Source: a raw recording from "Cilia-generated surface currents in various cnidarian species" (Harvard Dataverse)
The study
The authors applied a concentrated suspension of fluorescent beads to live cnidarians of many groups (corals, anemones, octocorals, hydrozoans, jellyfish and others) and filmed them to trace any water movement along the body surface. There are usually three specimens or colonies per species, with no recorded treatments or controls.

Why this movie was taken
It is one recording of that survey, specimen #3 of the scyphozoan Sanderia malayensis, probably the small polyp stage (inferred, not recorded). Beads are 1-5 µm; when they were added is not recorded. It is a single magnified colour view under red fluorescence lighting. Beads appear as bright dots, clumps or clouds, and as discs when out of focus; glow enlarges them. Cilia are not labelled and no tissue stain is recorded. The animal's orientation is unknown, it may fill only part of the view, and other objects may be substrate, dish or tools. The round black border is the edge of the optics. Beads can also move by sinking, leftover flow or the animal's own movements, or stick in mucus; whole-view shifts and focus or brightness changes can come from the camera or operator. Excerpt: 21.0 to 41.0 s of a 114 s video, chosen for a steady view; 300 frames, 0.0667 s apart (one in 2 kept), shrunk 2.25x. Scale unknown.

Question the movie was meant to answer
Do beads move relative to the animal's surface, and if so where, in which direction and how steadily?

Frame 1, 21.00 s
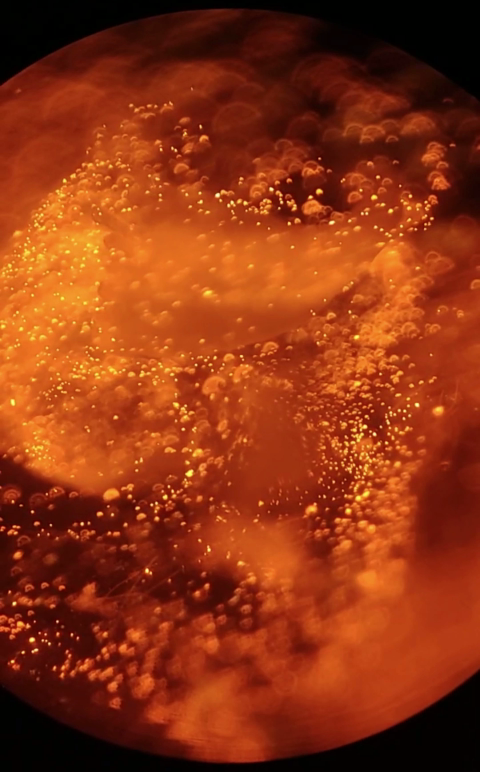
The subject is a living Sanderia malayensis, probably a polyp: a soft, two-layered body in which an outer epidermis and an inner gastrodermis sandwich a thin mesoglea, with a mouth and tentacles at the free end and a narrow stalk at the other. The broad, smooth shape is probably its column seen from the side. It narrows toward one end, and a faint, blunt finger at the broad end could be a tentacle, which would make that end oral. In the moon jellyfish Aurelia, the muscle-bearing skin cells of polyp tentacles carry cilia (PMC4524682), and gland cells supply mucus in scyphozoan polyps generally. Enough cilia beating in one direction would drag water along the surface, refreshing dissolved gases and moving food or debris. Muscle can also move water, by quick contraction or slow bending. Cilia-driven transport should be sustained and follow the body outline, while sinking or leftover flow should ignore it.

Beads crowd the water around the column and a glowing cloud beside its broad end, and a dense bank of them lies near the narrow end across a darker hollow. Those in the bank may be stuck in mucus or settled on the substrate. Fine threads nearby could be mucus, discharged stinging threads or stray fibres. One frame cannot show whether anything is moving.

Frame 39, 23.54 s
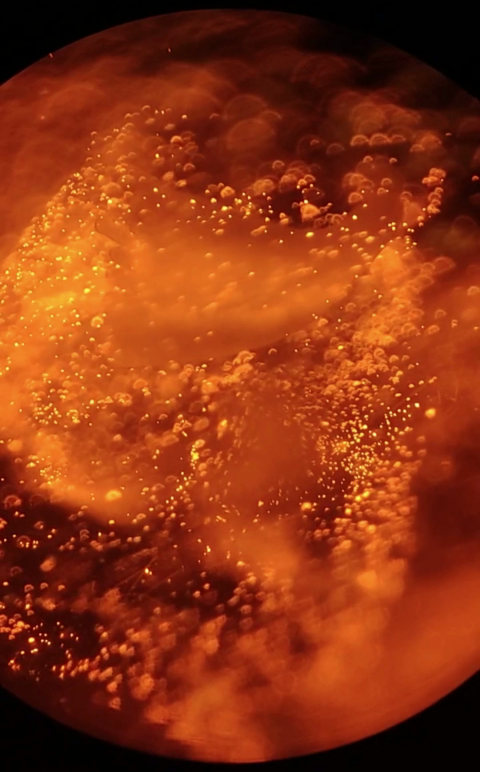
The water beside the polyp's broad end is already turning in a closed eddy, and beads stream along the column itself, so a sustained current is running. Beads pass along the near flank toward the broad end, swing away from the body beyond its rim, travel back along the outer side and climb the hollow's near rim to the flank again. The bright string at that rim is the climbing limb of this circuit. Over the smooth column, beads glide from the narrow end toward the broad end, while beads in open water on the free side approach the body.

The glowing lobe that advances past a fixed large bead is probably a cloud of suspended beads, not tissue. Its soft front moves with the beads in it and slides over marks on the substrate that stay put. The large bead is probably stuck to substrate or mucus, as are the unmoving bank and threads.

The polyp does move a little: its broad end and the blunt finger tilt toward the eddy side by about a fortieth of the column's length over 2.5 s while the narrow end hardly shifts. Slow muscular bending or a push by the water could cause this. It is far slower than the beads, so it cannot carry them round a loop.

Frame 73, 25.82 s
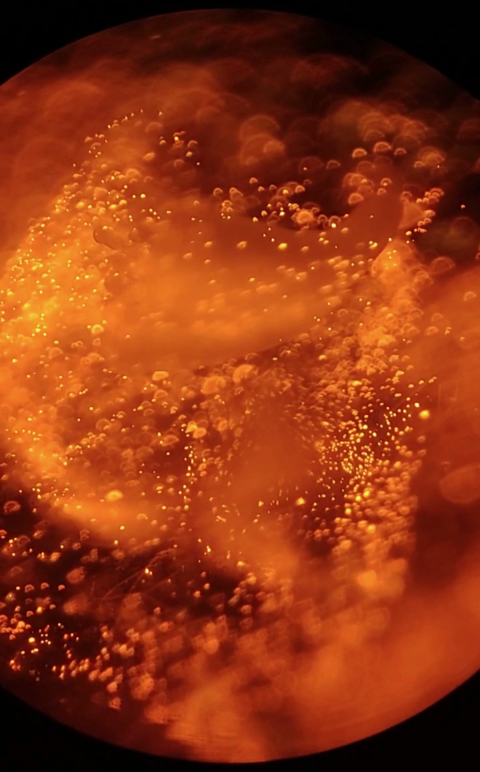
The eddy beside the polyp's broad end keeps turning in the same sense, with beads drawn up the hollow's near rim and swept along the flank. The brightest clump moves in small, nearly equal steps toward the flank, with no jerk to suggest a twitch, and a larger clump ahead of it appears to turn away from the body as the circuit requires. The string stretches because beads speed up as they near the flank, where travel is about three times faster than along the rim. Flow that quickens close to the body fits a drive at the epidermis, such as beating cilia, although bead depth also affects apparent speed.

The bead cloud spreads farther past the large fixed bead, its front advancing at about the pace of the beads within it. Over the smooth column, beads continue from the narrow end toward the broad end, faster toward the broad end. The broad end and its finger go on tilting slowly toward the eddy while the narrow end stays anchored, as a polyp bending above its stalk would do. That tilt runs at only a few hundredths of the flank speed to a tenth, so it is unlikely to be the pump. The far bank and threads barely shift.

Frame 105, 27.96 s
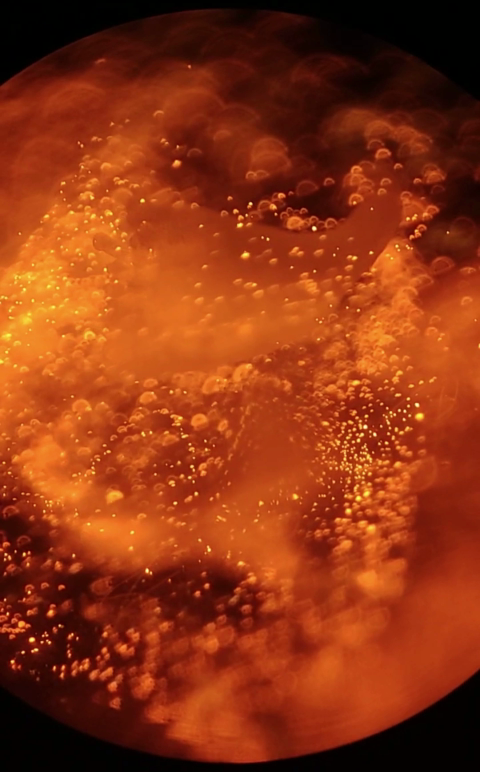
Beads beside the polyp's broad end keep travelling around a curved circuit, so water, possibly carrying mucus, is circulating there. The brightest clump advances from the rim toward the inner fold, where the flank meets the broad end, then turns across it; a clump farther along passes the fold and heads outward along the opposite side. On the outer side a bead creeps back toward the rim, closing the loop. Two clumps that began side by side separate widely, revealing strong shear or different depths, so one rigid sheet cannot be carrying both.

Cilia are a plausible steady drive. The spreading cloud is probably a passenger, since its front advances no faster than nearby beads travel. Other beads glide steadily over the column toward its broad end, without twitching, and quicken about threefold on the way, while the dense far bank barely shifts. On the free side, beads from open water descend to the body's edge and then turn along it, and some bend back outward near the broad end: a smaller turn in the opposite sense to the main eddy. Paired turns on the two sides fit a surface current leaving the broad end. That end still tilts slowly toward the main eddy, and the eddy's centre shifts the same way.

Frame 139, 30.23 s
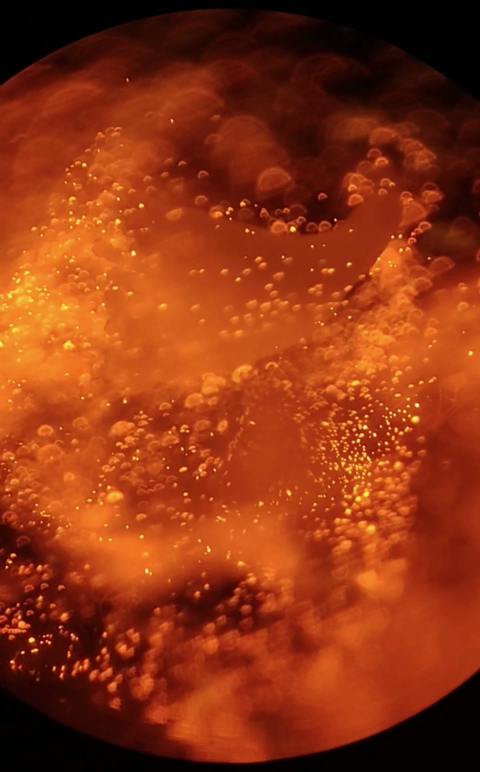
The polyp's surroundings keep circulating locally, with the same sense of rotation as before. A file of beads climbs the near rim, the clump at the inner fold moves across it and strings out along its far arc, and one bright bead on the outer side drifts back toward the rim in small, even steps. Travel along the fold is two to three times quicker than on the climbing limb and several times quicker than on the return side, as expected if the drive lies near the body at the fold, though differences in depth could also contribute.

The bead cloud keeps spreading outward, about a tenth of the column's length in 2.3 s, and now covers the fine threads. The large bead and several small ones seen through the cloud hold exactly the places they had before it arrived, so they are probably fixed to the substrate and say nothing about whether the tissue is still. The polyp's broad end continues its slow tilt toward the eddy above an unmoving stalk. Over the column, beads move from the narrow end to the broad end at a pace far above that tilt, which favours steadily beating cilia over body movement. Residual flow remains possible, since no cilia are visible.

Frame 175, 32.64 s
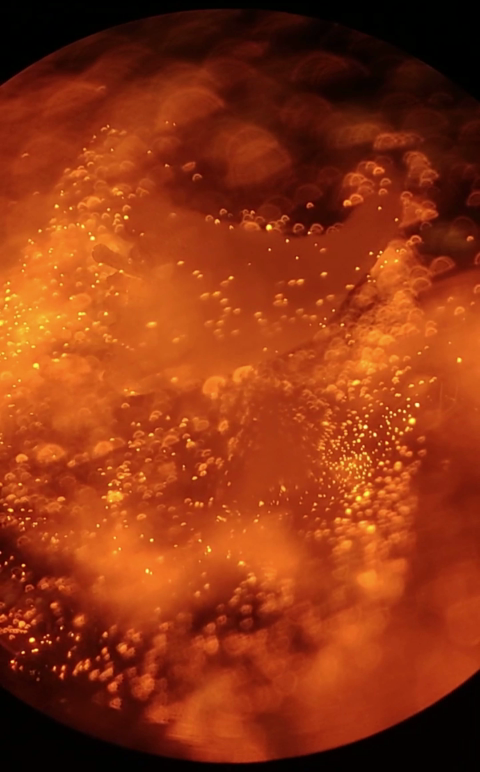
The circulation beside the polyp's broad end persists while the body's own slow tilt fades, which strengthens the case for a sustained drive such as beating cilia. A bright clump rounds the inner fold and travels along it without reversing. It covers roughly twice the distance per step late in the interval as at first, then dims, probably passing out of focus. Larger clumps on the outer side of the circuit travel much more slowly, and smaller beads draw in around the large fixed one. That contrast suggests a fast lane near the fold, although bead depth could contribute.

Across the smooth column, scattered beads glide together away from the dense far bank, quickening from the narrow end to the broad end. The column is now clearer, with a rounded tentacle-like finger at its broad end, so this flow probably runs from stalk to oral end. The bank stays almost unchanged, probably because most of its beads are stuck or sheltered, although beads along its inner margin are slowly drawn off toward the fold. The bead cloud still spreads over the substrate, so its glow is no guide to where the tissue lies. Residual flow remains possible.

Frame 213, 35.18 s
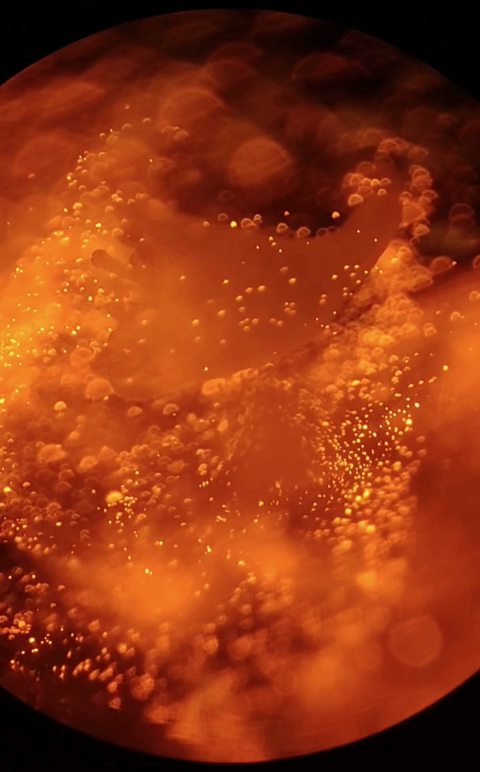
Beads keep travelling over and around the polyp's column in one steady direction, from the narrow end toward the tentacle-bearing end, as expected from cilia beating continuously rather than muscle twitching. Along the free edge, the brightest bead slides in small, nearly equal steps, while beads scattered over the column glide the same way, away from the far bank. On the opposite flank, beyond the fold, another clump moves the same way at higher speed. Pace over the column rises about threefold from stalk to oral end, then drops beyond the oral rim, which places the strongest flow near the rim.

The large clump beside the eddy stays put, and the smaller beads that had gathered around it stream past on one side and collect beyond it. It is therefore probably anchored, by mucus or to the substrate, within moving fluid. The polyp's oral end still creeps toward the eddy, but at less than a tenth of the speed of the beads passing over it, so body movement cannot explain them.

One caution: a strongly blurred bead, well off the focal plane, also drifts the same general way at a similar pace to the mid-column beads. The current may extend well away from the epidermis, so broader residual flow could be contributing.

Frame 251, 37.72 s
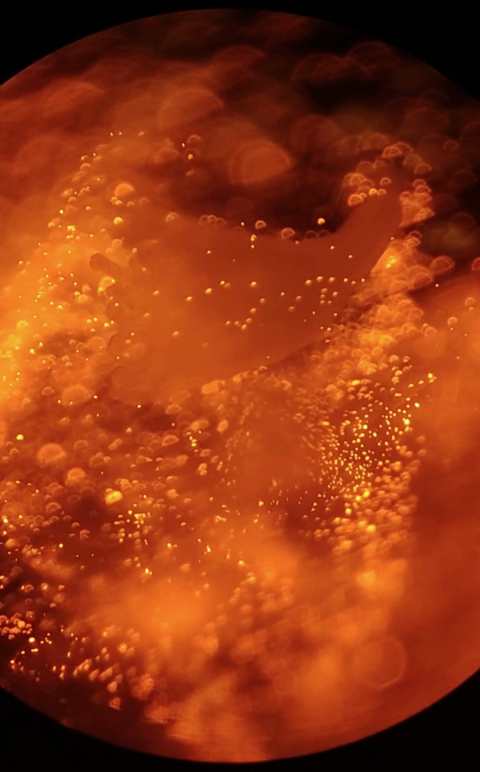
Fluid beside the polyp's oral end is still turning in a closed circuit while the body barely moves, so a sustained drive such as beating cilia remains more likely than shape change. A small group of beads climbs the near rim toward the inner fold, lengthening into a file and speeding up as it nears it. Another bright bead, past the fold, travels outward along the far side in nearly even steps. Beads by the large anchored clump edge back toward the rim, completing the loop, so their earlier gathering there was temporary.

Beads over the smooth column keep gliding away from the far bank. Those near the stalk move least and those near the oral end about three times as fast, so the water is accelerated along the column. The bright bead on the free edge appears to quicken as it leaves the body and then slow among other beads, which would fit the same pattern, though its fastest step makes its identity uncertain.

The blurred, off-plane bead also continues steadily the same general way, at least as fast as many of the column beads. Cilia may therefore be feeding a broader current, or residual flow may be contributing; no cilia are resolved to decide.

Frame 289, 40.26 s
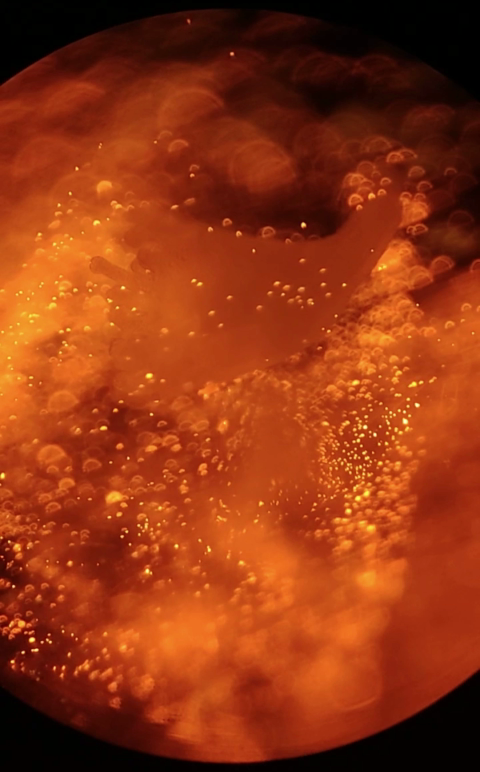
The polyp's surroundings keep circulating while its body is almost still, so the drive remains steady, as continuously beating cilia would provide. Bead groups climb the near rim, and bright beads streak through the inner fold, the fastest at about a fifth of a column length per second or more. Past the fold, beads spread outward along the far side at a slower, nearly even pace. The large clump beside the eddy holds its place, and a few small beads gather next to it. Over the column and along its free edge, beads still glide from stalk toward tentacles, though fewer now pass over the oral half and their pace there has eased. The far bank barely changes.

In the water beyond the free edge, two small, sharp beads enter from the periphery and move steadily toward the body, with a sideways drift opposite to that of the column beads. Single beads have approached this way since the start, so the inflow is lasting. A single uniform residual current could not produce both directions, so that explanation weakens. The inflow would replace water that a surface current carries off past the oral rim, but depth is unknown, and a residual eddy or convection could also reverse direction. Cilia therefore remain the favoured but unseen cause.

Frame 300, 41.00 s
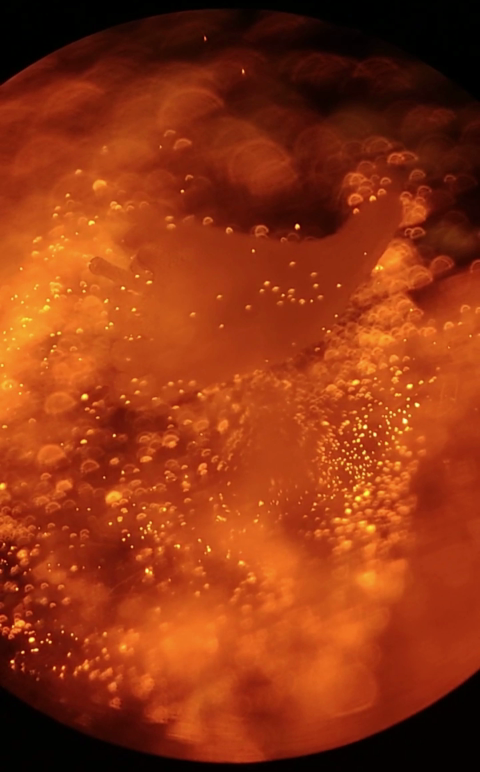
The current around the polyp slows as it leaves the inner fold, which suggests the strongest drive lies at or near that surface, as a band of beating cilia by the oral rim would provide. A bright bead sweeping along the fold loses roughly half to two-thirds of its speed within 0.7 s and curves outward, while a bead already farther out drifts on at a slow, nearly even pace. A change in depth could also contribute to the slowing.

The polyp's stalk, column and tentacle-like finger hold almost still, and the large clump stays fixed beside the eddy. Over the smooth column, beads glide on from stalk toward oral end, while the two beads in open water continue toward the body with opposite sideways drift. Opposed flows beside nearly still tissue make body movement an unlikely driver, but without resolved cilia a residual eddy cannot be excluded.

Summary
Sanderia malayensis, probably a polyp seen from the side, lies in water that moves steadily along its body for the whole 20 s. Its column tapers to a stalk that stays fixed and widens to an end bearing finger-like tentacles. Throughout, beads glide over the column from stalk toward this oral end, quickening about threefold, and race past the oral rim. Beyond it the current slows and curls into a closed eddy beside the body, present from 21.00 to 41.00 s; a smaller, partial turn of opposite sense lies on the free side, where open-water beads approach. A glowing lobe that spread past a fixed large bead is probably a cloud of suspended beads carried by this flow. The polyp itself bends slowly: its oral end swings about a sixth of a column length (near 10°) toward the eddy, fast at first and almost stopped by 41 s. Continuously beating cilia would explain the current best, though none are visible.

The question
Partly answered. Beads do move relative to the surface: stalk to oral end over the column, at roughly a thirtieth of a column length per second near the stalk, a tenth near the oral end and up to about a fifth at the inner fold beside the oral rim. The eddy returns at a few hundredths. Flow is steady, without twitches or reversal, though it eases somewhat over the oral half after about 35 s. The unmoving bank rules out whole-view drift, and the body's bending is several times to tens of times slower than the beads. The cause is not settled: bead depth is unknown, a blurred off-plane bead moved with the current, and leftover or convective eddies could contribute. Other specimens filmed in this survey show fast streams away from the animal too. In a stony coral, near-surface vortices vanish when cilia are arrested (PMC7200650); no such test was made here.

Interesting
First, fewer beads lie over the column at 41.00 s than at 21.00 s, by about a third, while the bank's number barely changes. Nearly all beads over the column are moving, so the current is probably washing through a dwindling supply rather than freeing stuck beads. Confidence is moderate, because the thinning glow affects counting. Repeated bead doses on live and ciliary-inhibited polyps would test this.

Second, flow peaks by the oral rim, with an eddy on one side and a weaker opposite turn on the other. A ciliated band there might pump water past the tentacles and recirculate particles, aiding capture or exchange; black corals make ciliary vortices around their mouths (PMC13319206). Confidence is low to moderate, since depth affects apparent speed. Depth-resolved tracking, tubulin staining and high-speed imaging of cilia would test it.

Third, the eddy's centre shifts the same way as the bending oral end, as expected if the eddy is tied to the polyp rather than to the dish. Confidence is low, because the dish flow could be pushing both. Tracking both while a polyp bends in still water, with and without active cilia, would decide.

